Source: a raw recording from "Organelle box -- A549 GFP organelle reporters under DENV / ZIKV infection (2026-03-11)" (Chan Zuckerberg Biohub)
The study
Live A549 human lung adenocarcinoma cells, each well carrying one GFP-tagged organelle marker, were imaged in 3D every 6 h on a spinning-disk confocal: two uninfected wells, one with Dengue virus and one with Zika virus. Filming began a few hours after virus was added to the infected wells; no dose is given.

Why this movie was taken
It is one field of many in a systematic collection comparing organelle reporters with and without infection, and was not chosen for what it shows. This is an uninfected control, well A5. Left: GFP-tagged EDC4, a P-body marker, as a maximum projection that may not span the cells' whole depth (gamma 0.7, fixed contrast; the brightest parts can saturate). Right: one plane of label-free phase, reconstructed from brightfield, of the same field. 0.353 µm per pixel. Only four frames, at 0, 6, 12 and 18 h after the first, so cells can move, divide or detach unseen between them. Bleaching, drift and focus are uncorrected. Fields of one well may overlap and are not independent replicates.

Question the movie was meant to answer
How are the EDC4 signal and the shape, number and arrangement of uninfected cells distributed over 18 h, and do they change, as a baseline for the infected wells?

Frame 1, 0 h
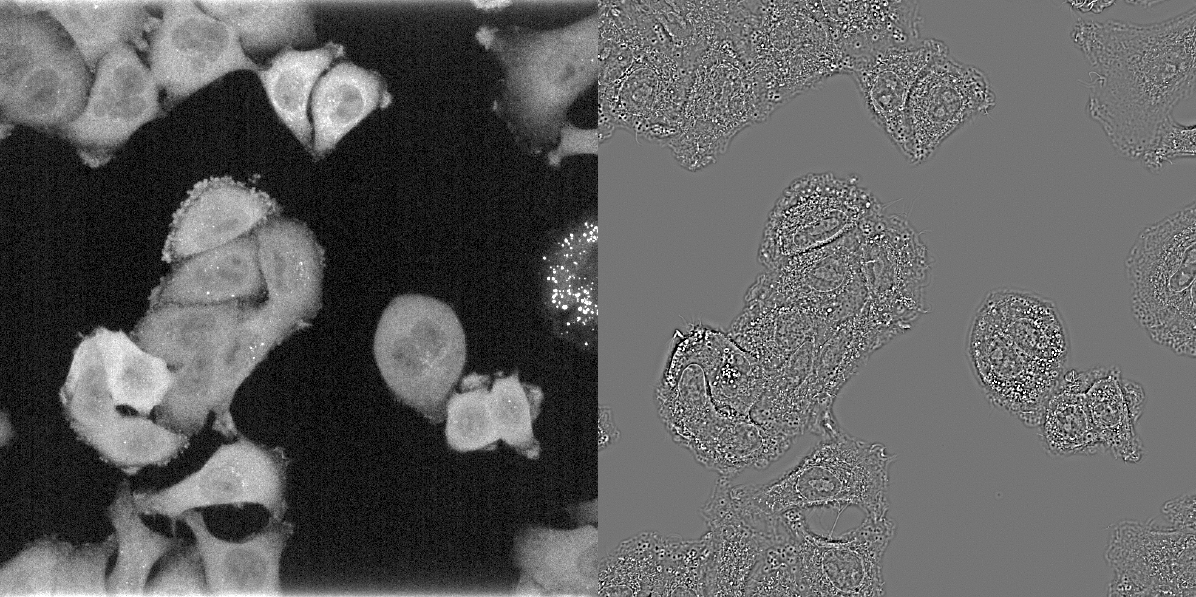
These are A549 lung epithelial cells reporting P-bodies, cytoplasmic condensates where untranslated mRNA gathers with decay enzymes. EDC4 is a scaffold that helps couple the decapping enzyme DCP2 to its activator DCP1, and it exchanges between condensates and a soluble pool. Puncta therefore report assembly, not decay rate. Flaviviruses are known from other work to disturb P-bodies and stall the exonuclease XRN1, so this uninfected well asks how much EDC4 pattern and cell behaviour vary without virus.

At the start the culture is subconfluent: cells hold together in islands bordered by open substrate, with ruffled or spiky free edges, and phase shows spread cells with intact nuclei. Most cells carry a diffuse signal with few or no small puncta, scattered through the cytoplasm or near the nucleus. One cell at the field's edge is strikingly different, packed with bright puncta over a dim cytoplasm, yet it looks well spread in phase. Even with its puncta, its mean signal is only a little over half the field's average, so much higher expression is a poor explanation, though saturation hides some of it. It may condense EDC4 more readily, or be stressed; one frame cannot decide.

The diffuse signal also reaches the nuclei, with darker patches that are probably nucleoli. Cytoplasm projected over the nucleus could contribute, as could autofluorescence or cleaved GFP, so diffuse brightness is an uncertain measure of soluble EDC4. Small, bright paired cells may be recent daughters or simply thicker, less spread cells.

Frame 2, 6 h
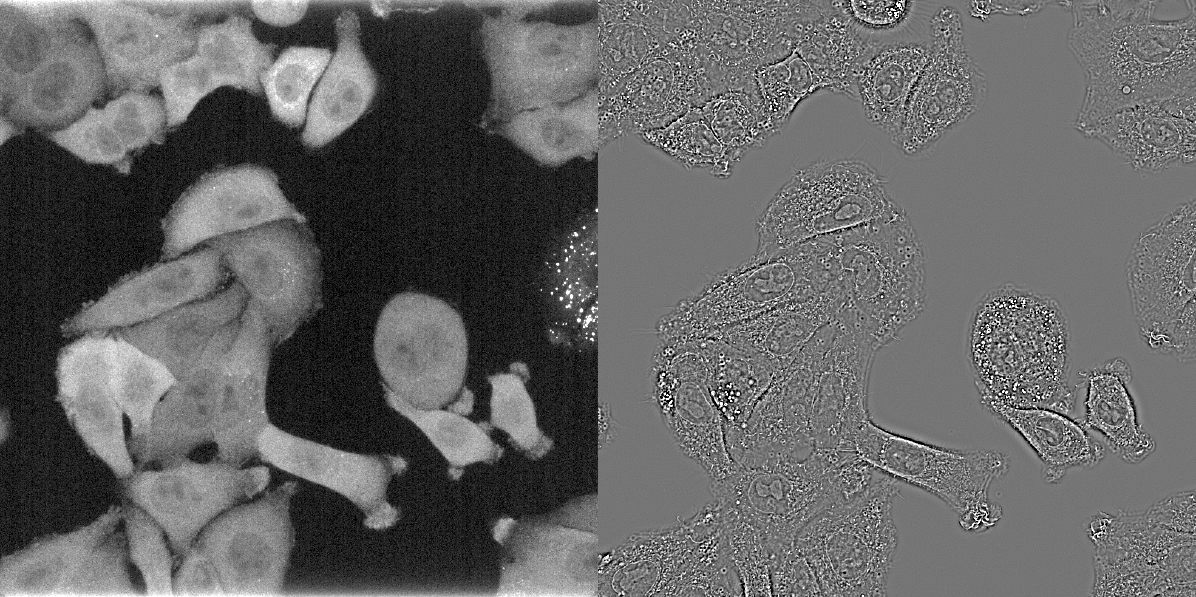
The cells are crawling and reshaping while most contacts hold, and they cover about half the field, up from about two fifths. The central island has closed most of the space to the cluster below, leaving only small gaps. An elongated cell now reaches from the island's flank onto open substrate, with a ruffled far end suggesting actin-driven protrusion; whether it migrated there or arose by division was not captured. The two small cells beside the large oval cell have elongated and pulled apart to a narrow bridge, which fits daughters respreading after division but does not prove it. A round, compact cell at the upper edge could be mitotic or detaching.

EDC4 stays mostly diffuse, and puncta look sparser in several island cells, while one cell keeps a cluster beside its nucleus. Dissolving P-bodies could explain this, as could focus or movement out of the projected depth; bleaching is a weaker candidate, because the diffuse signal falls only about 5%. The punctum-rich cell keeps its many condensates and remains spread. That persistence fits a lasting difference, such as a stronger tendency of its EDC4 to condense, better than brief stress, though sustained stress remains possible.

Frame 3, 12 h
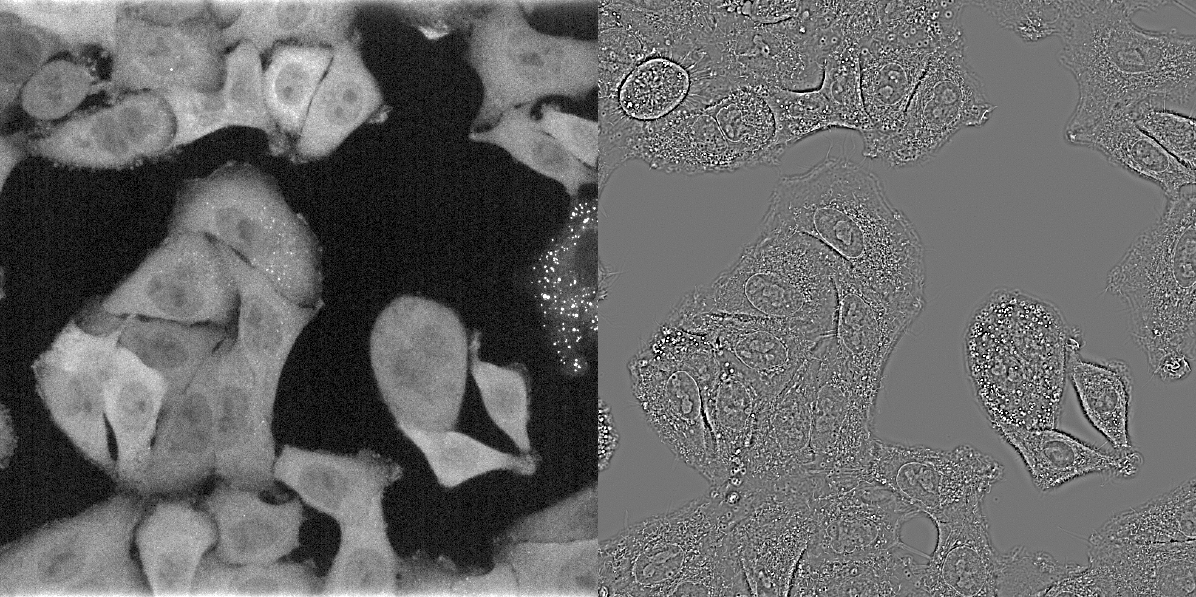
The central island rearranges internally as its cells slide past one another and spread, while it stays joined to the cluster below. Its leading cell now fans into a broad, thin lamella over open substrate and carries many scattered puncta. It is probably the former cap cell, flattened from about 840 to 1,330 µm²: it holds the same place at the island's tip, and its dimmer diffuse signal, summed over the larger area, comes close to the cap cell's earlier total. The neighbour that had the perinuclear cluster remains possible across a six-hour gap. If it is the cap cell, it has gained visible puncta by assembly or by flattening into the projected depth. The puncta have not simply kept fading, so bleaching alone is a poor explanation for the sparser pattern at 6 h.

The elongated cell has shortened and broadened, and now adjoins another cell beside a small gap. The two small cells now meet at their tips, and the large oval cell beside them has enlarged its footprint by about a fifth. In the upper island, where spread, dim cells lay at 6 h, one cell is now smooth and compact with retraction fibres around it; darker patches in its projected signal suggest an intact nucleus and argue against metaphase. The punctum-rich cell keeps its condensates for a third frame, around a dark nucleus, supporting a stable cell-to-cell difference.

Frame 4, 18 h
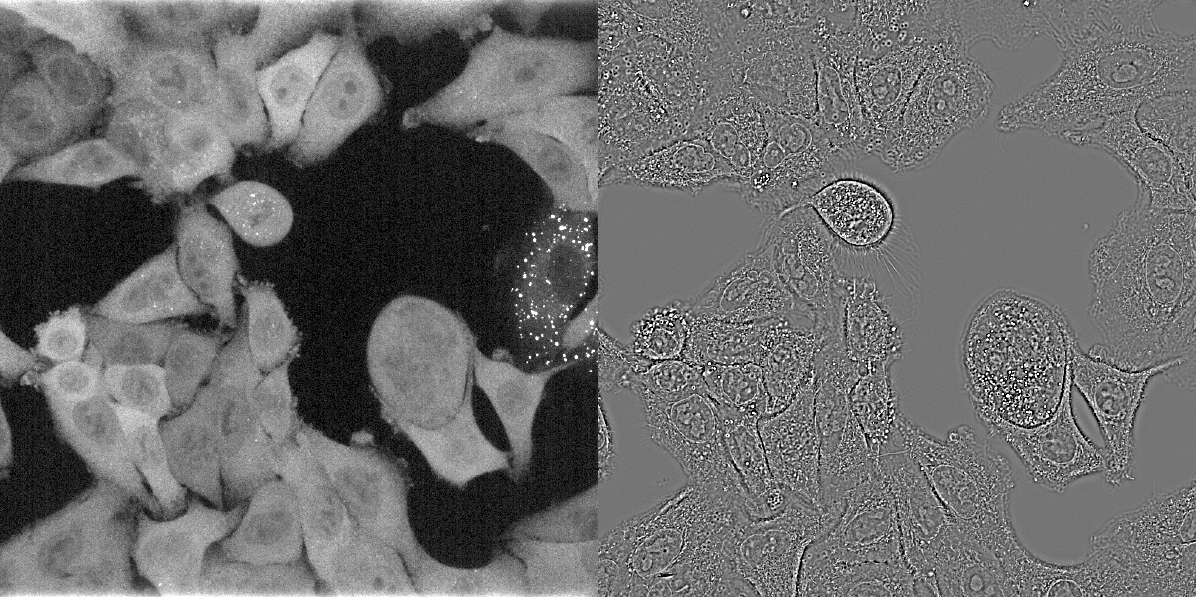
The uninfected culture is becoming more crowded, probably by division: cells now cover about 65% of the field. At the island's flank, where two bright cells and probably a third overlapping them lay, there are now five bright cells, four of them small, with intact nuclei, and compact, ruffled cells line the opposite edge. Similar brightness within the bright group fits inherited reporter levels, but mitosis fell between frames and neighbours could have moved in. In the upper island the compact cell is gone and flat cells fill its place, so it has probably respread, with or without dividing. Thin lamellae from the upper and central islands now reach each other.

The broad leading lamella is gone. A teardrop-shaped, punctum-bearing cell lies within its former area, and fine fibres fan out from it to the line where the lamella's edge had been. These are very probably retraction fibres left at adhesion sites, so this is very probably the leading cell, pulled in to about a third of its area. It shows no more puncta than before, so their denser look needs only the same condensates gathered into a smaller footprint. P-bodies dissolve around nuclear envelope breakdown in other cells (PMC3534667), so the puncta, like the dark nuclear patches, argue against metaphase; early mitotic rounding, detachment or stress remain possible.

The punctum-rich edge cell, now more fully in view, keeps its condensates around a dark nucleus, while the large oval cell stays diffuse. Baseline therefore includes strong, lasting heterogeneity without virus.

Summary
Uninfected A549 cells crawl, exchange contacts and appear to multiply while most keep EDC4 largely diffuse. EDC4, a decapping scaffold, moves between a soluble pool and P-bodies, so puncta report local condensation rather than mRNA decay rate.

At 0 h the cells form islands with ruffled free edges; most have few or no puncta, but one edge cell is packed with them. By 6 h the central island has nearly closed onto the cluster below, an elongated cell reaches onto open substrate, and puncta look sparser in several cells. At 12 h the island has rearranged, its leading cell forms a broad lamella with many scattered puncta, and a cell in the upper island has rounded. By 18 h that rounded cell is gone and flat cells fill its place. The lamella has been withdrawn: a teardrop-shaped cell with puncta sits inside its former outline, with retraction fibres reaching to where its edge had been. Smaller bright cells crowd the island's flank, probably after unseen divisions. The edge cell stays punctum-rich and spread throughout.

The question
The movie answers this partly. In all four frames EDC4 is mainly diffuse, with few puncta in most cells and many in one persistent outlier. The typical diffuse signal falls only about 6% over 18 h, so bleaching is slight. In the central island puncta look sparser at 6 h and recover by 12 h, most clearly in the leading cell, so they vary without a steady trend there. Most puncta are too faint for reliable field-wide counts. Cell cover rises from about 40% to 51, 58 and 65% of the field, and cover also rises in the three other uninfected fields examined. Spreading, division and migration into view cannot be separated. A few cells round, but no widespread rounding or loss is visible. Six-hour gaps, uncertain identities, limited projected depth and uncorrected focus prevent rates. One field cannot set the well's baseline, and this movie shows nothing about infection.

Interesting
1. The punctum-rich cell has dimmer cytoplasm and nucleus than many punctum-poor neighbours, and its mean signal, puncta included, is only about half the field's, although its brightest puncta saturate. High expression therefore explains it poorly; its EDC4 may condense more readily, or its neighbours' diffuse signal may include cleaved GFP. A field from the other uninfected well also contains punctum-rich cells with dim cytoplasm, so this is not a single oddity. The contrast is clear, the cause uncertain. Staining for endogenous EDC4, DCP1A and the stress-granule marker G3BP1, a GFP blot, and photobleaching recovery would help.

2. The leading cell, probably the former cap cell, shows more puncta after flattening at 12 h, and very probably keeps them as it pulls in by 18 h. P-bodies might respond to spreading or the cell cycle: in another cell line they rise through S phase and dissolve at mitosis (PMC3534667). Flattening could also simply bring more of them into the projection; confidence is low. Imaging every few minutes with a cell-cycle reporter and full-depth punctum counts would test this.

3. The large oval cell hardly moves but grows, its footprint rising from about 1,030 to 1,280 µm² and its summed signal by about a quarter. At 0 h it appears to have two nuclei with a fine perinuclear EDC4 cluster that is not seen later. Its cytoplasm is unusually granular in phase from the start, increasing slightly only at 18 h, which focus could explain. It could be polyploid, senescent or vacuolating. DNA and lysosome dyes, lipid staining and 3D volume measurement could distinguish these.

